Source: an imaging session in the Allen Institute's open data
# Inhibitory cells of the visual cortex that prefer an empty screen

Show a mouse an hour of flashing photographs, then stop. In the mouse described here, a large group of inhibitory neurons near the surface of the visual cortex became much more active within three seconds of the last picture, and stayed active through five minutes of empty grey. They had been about as active before the first picture appeared. The hour of seeing had been holding them down.

The same cells surged whenever a single picture was left out of the sequence, a response that is easy to read as surprise. Here it looks more like the first second of a return to rest. Less expected still, one of the eight photographs acted on the circuit partly as a blank screen did. While it was flashing, about two thirds of the recorded inhibitory cells became more active, and a small, mostly deep group became less so.

## The circuit and the experiment

Other work has divided the inhibitory neurons of the cortex into families, named after molecules they make. PV cells inhibit the cell bodies of excitatory neurons, and somatostatin (SST) cells inhibit their dendrites. VIP cells, common in the upper layers, mainly inhibit SST cells and are inhibited by them in return. Layer 1, at the surface, has further types of its own. SST cells favour high-contrast patterns, whereas VIP cells favour faint ones and are often suppressed by strong contrast (eLife 2020, PMC7591255).

In this Allen Institute session, a female mouse nearly five months old carried the calcium indicator jGCaMP8s in all these families at once. A two-photon microscope followed eight planes of primary visual cortex, 36 to 292 µm deep, about 9.5 times a second. The account rests on 433 cell bodies, leaving out those that were dim, at the edge of the view, or probably seen twice. Their molecular types are unknown, so every assignment to a family below is a guess. Activity is given as a change in brightness, in percent of each cell's average during the task, and ± marks a standard error.

The mouse performed a task it had been trained on. One of eight familiar photographs flashed for a quarter of a second every 0.75 s, with grey in between. When the photograph changed, a prompt lick earned water. On 192 occasions a flash was skipped. Five minutes of grey screen came before and after the hour, and a short repeated film ended the session.

The mouse reported 98 of 144 changes in the first 43 minutes, typically after 0.38 s. It then largely gave up, reporting 8 of the last 95. It mostly stood or shuffled on its running disc. No pupil or eye measurements were available.

## 1. Pictures tend to suppress shallow cells and drive deep ones

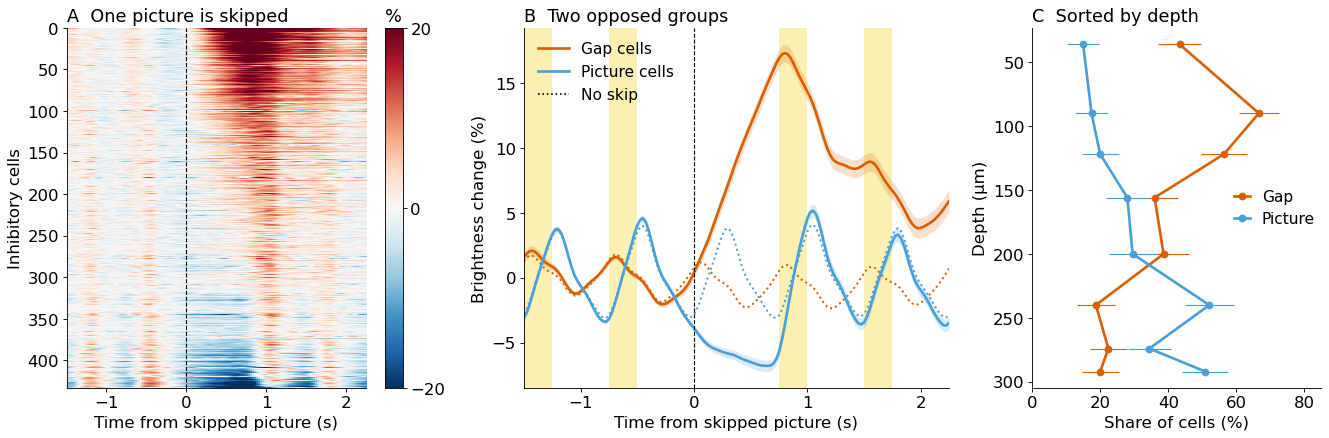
*A: all cells around a skipped flash, ordered using a separate half of the skips; red is brighter. B: group averages, with pictures marked in yellow. C: each group's share at each depth.*

Skipped flashes reveal what a picture does to a cell, by showing what happens without it. Pictures suppressed 167 cells (39%), called gap cells here. They excited 131 (30%), called picture cells, the most responsive of which began to brighten about 50 ms after picture onset. The remaining 135 lay in between. The groups are two ends of a continuum, and counting slower effects brings the suppressed share to about half. The preferences were stable: every gap cell and 95% of the picture cells identified in the first half hour kept their sign in the second.

The balance reversed over about 200 µm of depth. In the three shallowest planes, 56% of cells were gap cells and 17% picture cells. In the three deepest, the shares were 20% and 45%. Gap cells were most common at 90 µm, around the top of layer 2, where they made up two thirds of the population.

VIP cells are known to be suppressed by familiar pictures in this task and to ramp up when one is omitted (eLife 2020, PMC7043888). Many gap cells are therefore probably VIP cells, and many picture cells SST or PV cells driven by their excitatory neighbours. But gap cells also made up 43% of the plane at 36 µm, well inside layer 1, where VIP cells are a minority. The behaviour probably extends beyond one family.

## 2. The response to a missing picture starts before it is missing

Gap cells had brightened by 14.4 ± 0.5% about 0.6 s after a picture failed to appear. As a group they rose on 190 of the 191 skips that could be measured.

The rise did not begin at the missing picture. In every ordinary cycle, gap cells reached their low point about 0.2 s after a picture went off and then started to climb. The next picture normally cut the climb short, leaving a ripple of only 3%. When no picture came, the climb steepened smoothly and carried on. It had already reached more than half of its greatest steepness before the picture was due.

The ramp needed neither effort nor movement. It measured 14.6% while the mouse was working and 13.9% after it had given up. It was about 15% whether the mouse had just been still or moving, although running during the skip itself added to it, giving 21% against 13%. Skips did affect behaviour: the working mouse licked falsely at 38% of pictures that followed a skip, against 16% of ordinary repeats. Yet the ramp was the same, about 15%, whether or not such a lick followed.

The simplest mechanism is recovery. Each picture delivers a pulse of suppression, and the cells climb back as it wears off. Electrical recordings in the same task likewise found that visual cortical firing ramps through an omission with no break at the expected time (Science Advances 2025, PMC12094227). Anticipation could also contribute, however, and slow calcium signals could hide a small, precisely timed addition.

## 3. The ramp leads to a level that lasts for minutes

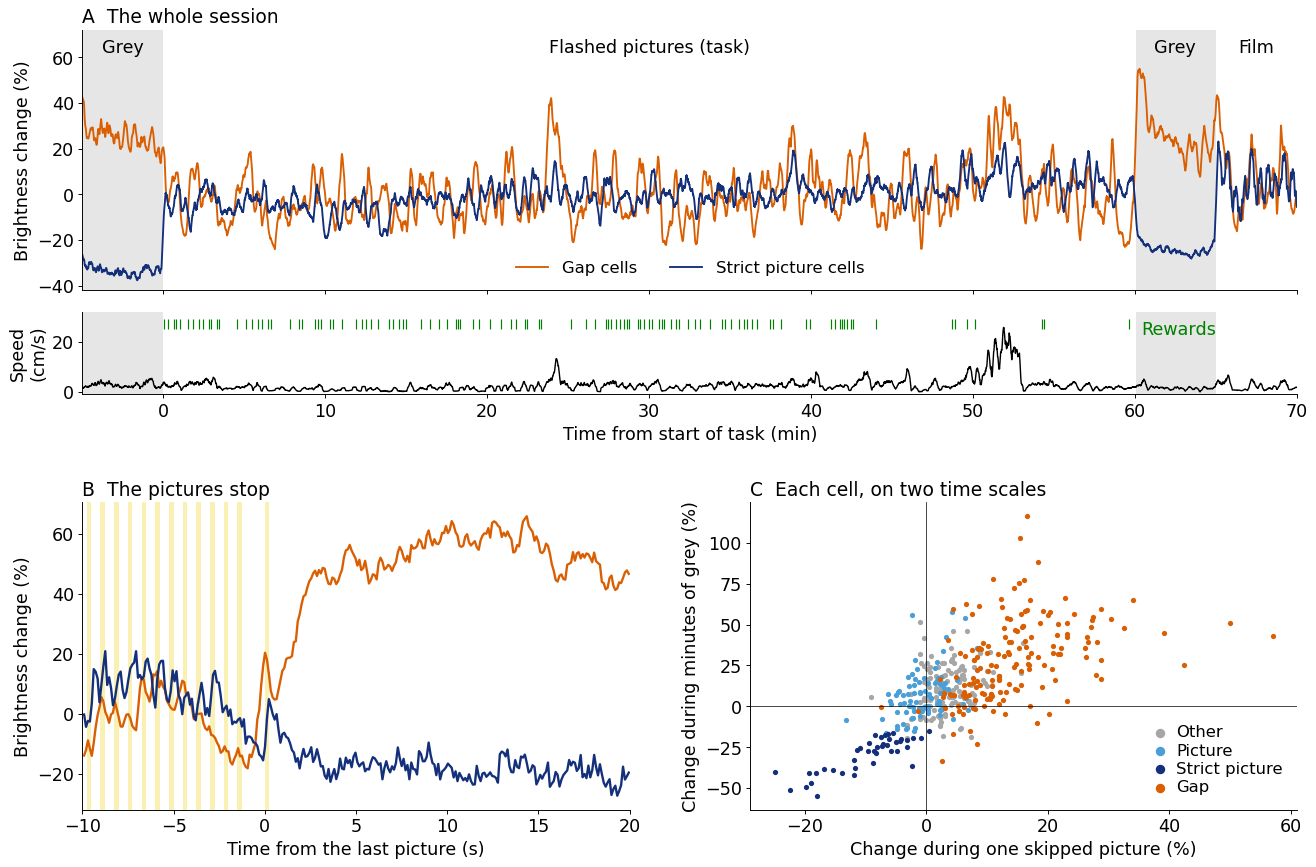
*A: gap cells and the picture cells most dependent on pictures, with running and rewards below. B: the end of the task; the second-to-last flash happened to be skipped. C: one dot per cell.*

If the ramp is recovery, gap cells should be highly active whenever the screen stays blank. They were. In the grey period before the task they were 26% brighter than in the first five minutes of pictures. In the grey period afterwards they were 31% brighter than in the last five minutes of pictures, and still 27% brighter in the fifth minute, long after any particular flash could have been expected. Just after the final flash they overshot to more than 50%. That surge may include a jolt of arousal, since the in-between cells and many picture cells also rose by about 30%.

Running does not explain the lasting differences, which were 26% and 23% when only still moments were compared. Slow fading of the indicator or drift of focus would not produce abrupt steps in opposite directions at the two ends of the hour.

Across all 433 cells, the response to one skipped flash predicted the response to minutes of grey, with a rank correlation of 0.68. At the far end from the gap cells lay 41 picture cells that dimmed by more than 10% in both grey periods, on average by about 30%. These are called strict picture cells here. They were 9% of the population, and 32 of them lay at 200 µm or deeper. Their dependence on a patterned screen makes them the best candidates for SST cells. The other 90 picture cells answered each flash but were on average no less active in prolonged grey.

Deep gap cells were an exception to the recovery account. The 99 gap cells in the shallowest three planes ramped by 15% during a skip and sat 37% higher in grey. The 33 in the deepest three ramped by 11% but sat only 8% higher in grey. Their ramp may be a passing rebound, so similar responses to an omission could have different causes at different depths.

## 4. One photograph acts like a partial blank

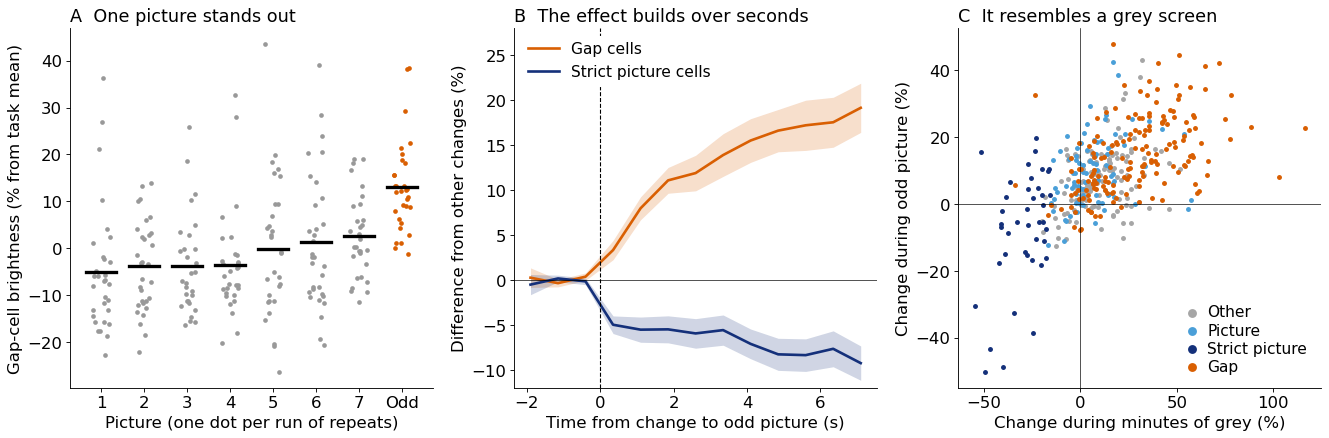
*A: gap-cell activity during each run of a repeated picture; bars are means. B: the time course after a change to the odd picture. C: each cell's response to that picture against its response to grey.*

Seven photographs held the gap cells at broadly similar levels. During the eighth, the odd picture, they were 14.8 ± 2.3% brighter. That equals the ramp during a skipped flash and is about half the effect of removing pictures altogether. In 5,000 shuffles of the picture labels, no picture ever stood out as much.

The effect was widespread. The odd picture significantly raised 281 cells and lowered 38, and the average rose at every depth. The strict picture cells went against the tide, falling by 7.5 ± 1.2% as a group. Only 26 of the 41 fell individually, however, and six that dropped by 30 to 50% supplied most of the fall. Cell by cell, the response to the odd picture resembled the response to grey, with a rank correlation of 0.56.

The two groups moved at different speeds. Strict picture cells showed more than half of their eventual shortfall on the very first flash. Gap cells accumulated their excess over several flashes, with a time constant of about 2.3 s (95% interval 1.3 to 4.3 s). Their brightness therefore reflected the last few seconds of viewing. Some of that slowness may belong to calcium handling and not to firing.

The picture might simply have aroused the mouse, but several observations argue against this. Running speed was the same as for other pictures, 2.9 against 3.1 cm/s. The gap cells' excess was 16% when the mouse was neither moving nor licking, and 17% after it had given up the task. And the strict picture cells, which rose with running, fell with this picture. Without the pupil, some contribution from arousal remains possible.

The picture was not invisible to the circuit. It drove the 90 other picture cells as well as the rest did, about 4% per flash, and raised their sustained level by about 10%. Each flash still put a dip in the gap cells' activity. The working mouse reported only 9 of 18 changes to it, but did worse with another picture that had no such effect. The odd picture was also not unique at first: early in the session a second picture raised gap cells about as much, and then lost its effect.

A plausible guess is that the odd picture has little contrast, or little of the right structure, in the part of the visual field that this patch of cortex serves. It would then drive some SST cells poorly and release the cells they inhibit. Faint patterns can also excite VIP cells directly. The photographs were not available to test either idea. Whatever the cause, the identity of a familiar picture shifted the sustained activity of most of the local inhibitory population.

## 5. The opposed groups rise and fall together with the animal's state

These results suggest a see-saw, with strict picture cells pushing gap cells down. The groups' spontaneous fluctuations show no such opposition.

Beyond the effects of picture identity and slow drift, a single shared fluctuation accounted for 32% of the flash-to-flash variation in activity, and 99% of cells followed it in the same direction. It tracked running, with a correlation of 0.64. Compared with stillness, running raised gap cells by 21% and strict picture cells by 10%, and the cells followed the running disc by 0.1 to 0.3 s.

The two supposed opponents were thus positively correlated during the task, at 0.47, and nearly as strongly within still moments. A harsher correction for light from surrounding fibres left 0.32. Allowing for running speed throughout left only about 0.15, and the two corrections together left nothing. The groups shared the animal's state, but no see-saw emerged beneath it.

Other stimuli did not produce a see-saw either. The photograph that drove strict picture cells best, 11% above their average, left gap cells at their usual level. During the film, the two groups' average time courses were nearly unrelated, with a correlation of −0.12.

The groups were clearly opposed only in their responses to pictures coming and going, and to the odd picture. Any inhibition between them must operate beneath a strong common drive, probably from local excitatory cells and from arousal-related transmitters such as acetylcholine. This agrees with reports that running raises VIP, SST and PV activity together during visual stimulation (eLife 2016, PMC5030095). It also means that this session cannot establish that the strict picture cells are what suppresses the gap cells.

## 6. The cells register a change whether or not the mouse reports it

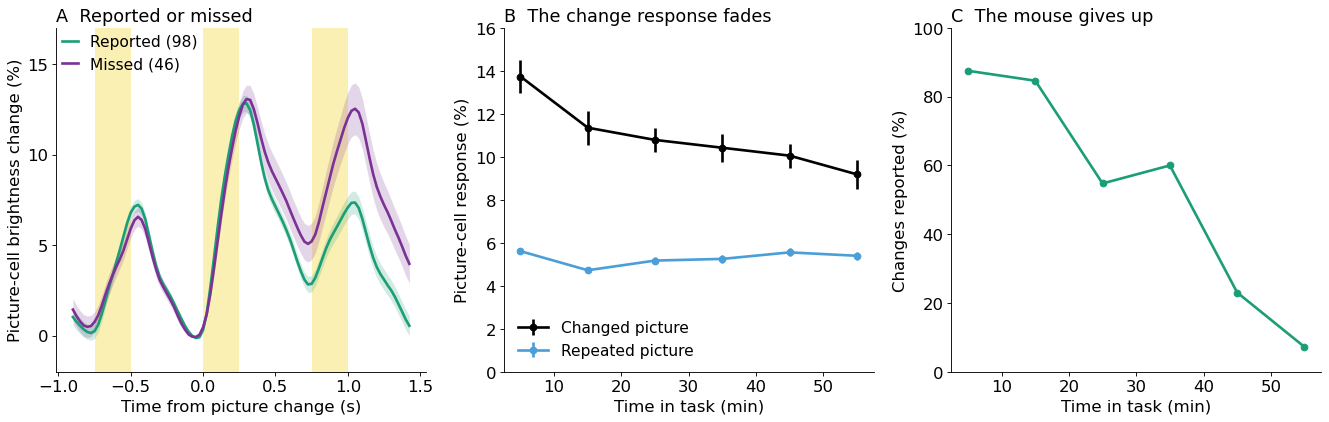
*A: picture cells around changes during the working period. B: their responses to changed and repeated pictures across the hour. C: the mouse's performance.*

A changed picture doubled the picture cells' response, from 5.3% to 10.6%, and 116 of the 131 showed the increase individually. By the next flash the response was back to its ordinary size. Even gap cells gave a small positive response to a change. The likely cause is adaptation in the excitatory inputs: a repeated picture uses inputs that have just been active, and a different picture recruits rested ones.

The earliest part of this response, before the typical lick, was nearly the same for reported and missed changes, 9.2% and 8.7%. On a scale where 0.5 is chance and 1 is perfect, the population distinguished changes from repeats in held-out trials at 0.96 for reported changes and 0.91 for missed ones. It still reached 0.88 for the changes ignored after the mouse gave up.

Nor did the cells give much warning of a mistake. Their activity in the 1.5 s before a repeated picture predicted a false lick at only 0.58, no better than timing and picture identity did, at 0.59. False licks were not preceded by an enlarged picture response.

The clear difference came after the act. In the second or two following a reported change, the population was 3.9 ± 1.2% dimmer than after a miss. The mouse halted to drink, and allowing for that cut the difference to an uncertain 1.8 ± 1.2%. These cells carried the evidence for a change, while the decision to use it was probably made elsewhere.

## 7. Over the hour, the response to change wears down

The picture cells' response to a repeated picture barely altered across thousands of flashes: 5.6% in the first ten minutes and 5.4% in the last ten. The gap cells' ramp showed no decline either. The response to a changed picture, however, fell from 13.7% to 9.2%. The extra response that marks a change was more than halved, and it shrank in 106 of the 131 picture cells.

A general loss of signal would have reduced all these responses. The picture cells' baseline crept up by about 13%, but the decline was as large in cells whose baseline held steady. Changes did come more often late in the session, because fewer premature licks postponed them, but the decline survived allowing for this and for running. It appeared in both reported and missed changes. The extra response shrank steadily, starting well before the mouse gave up.

One guess is a second, slower form of adaptation. All eight pictures return every few minutes, so the inputs serving each may never recover fully, although a longer absence did not clearly restore a picture's effect. Waning thirst or attention could also contribute, and one session cannot separate these from the passage of time.

## What this suggests about the circuit

In this one mouse, a blank screen did not quieten the inhibitory network. It changed which cells were active. Shallow cells dominated in grey, and a quarter-second picture every 0.75 s was enough to keep them suppressed for an hour while mostly deeper cells answered the flashes. A skipped flash, one odd photograph and the end of the task raised largely the same cells by different amounts. Movement raised both groups together.

If the gap cells are mostly VIP and layer 1 cells, and the strict picture cells mostly SST cells, then each lull in visual input changes the source of inhibition on the dendrites of excitatory neurons. That could make the cortex more sensitive when there is little to see. This remains a hypothesis, since excitatory cells were not recorded and no cell was stimulated or silenced.

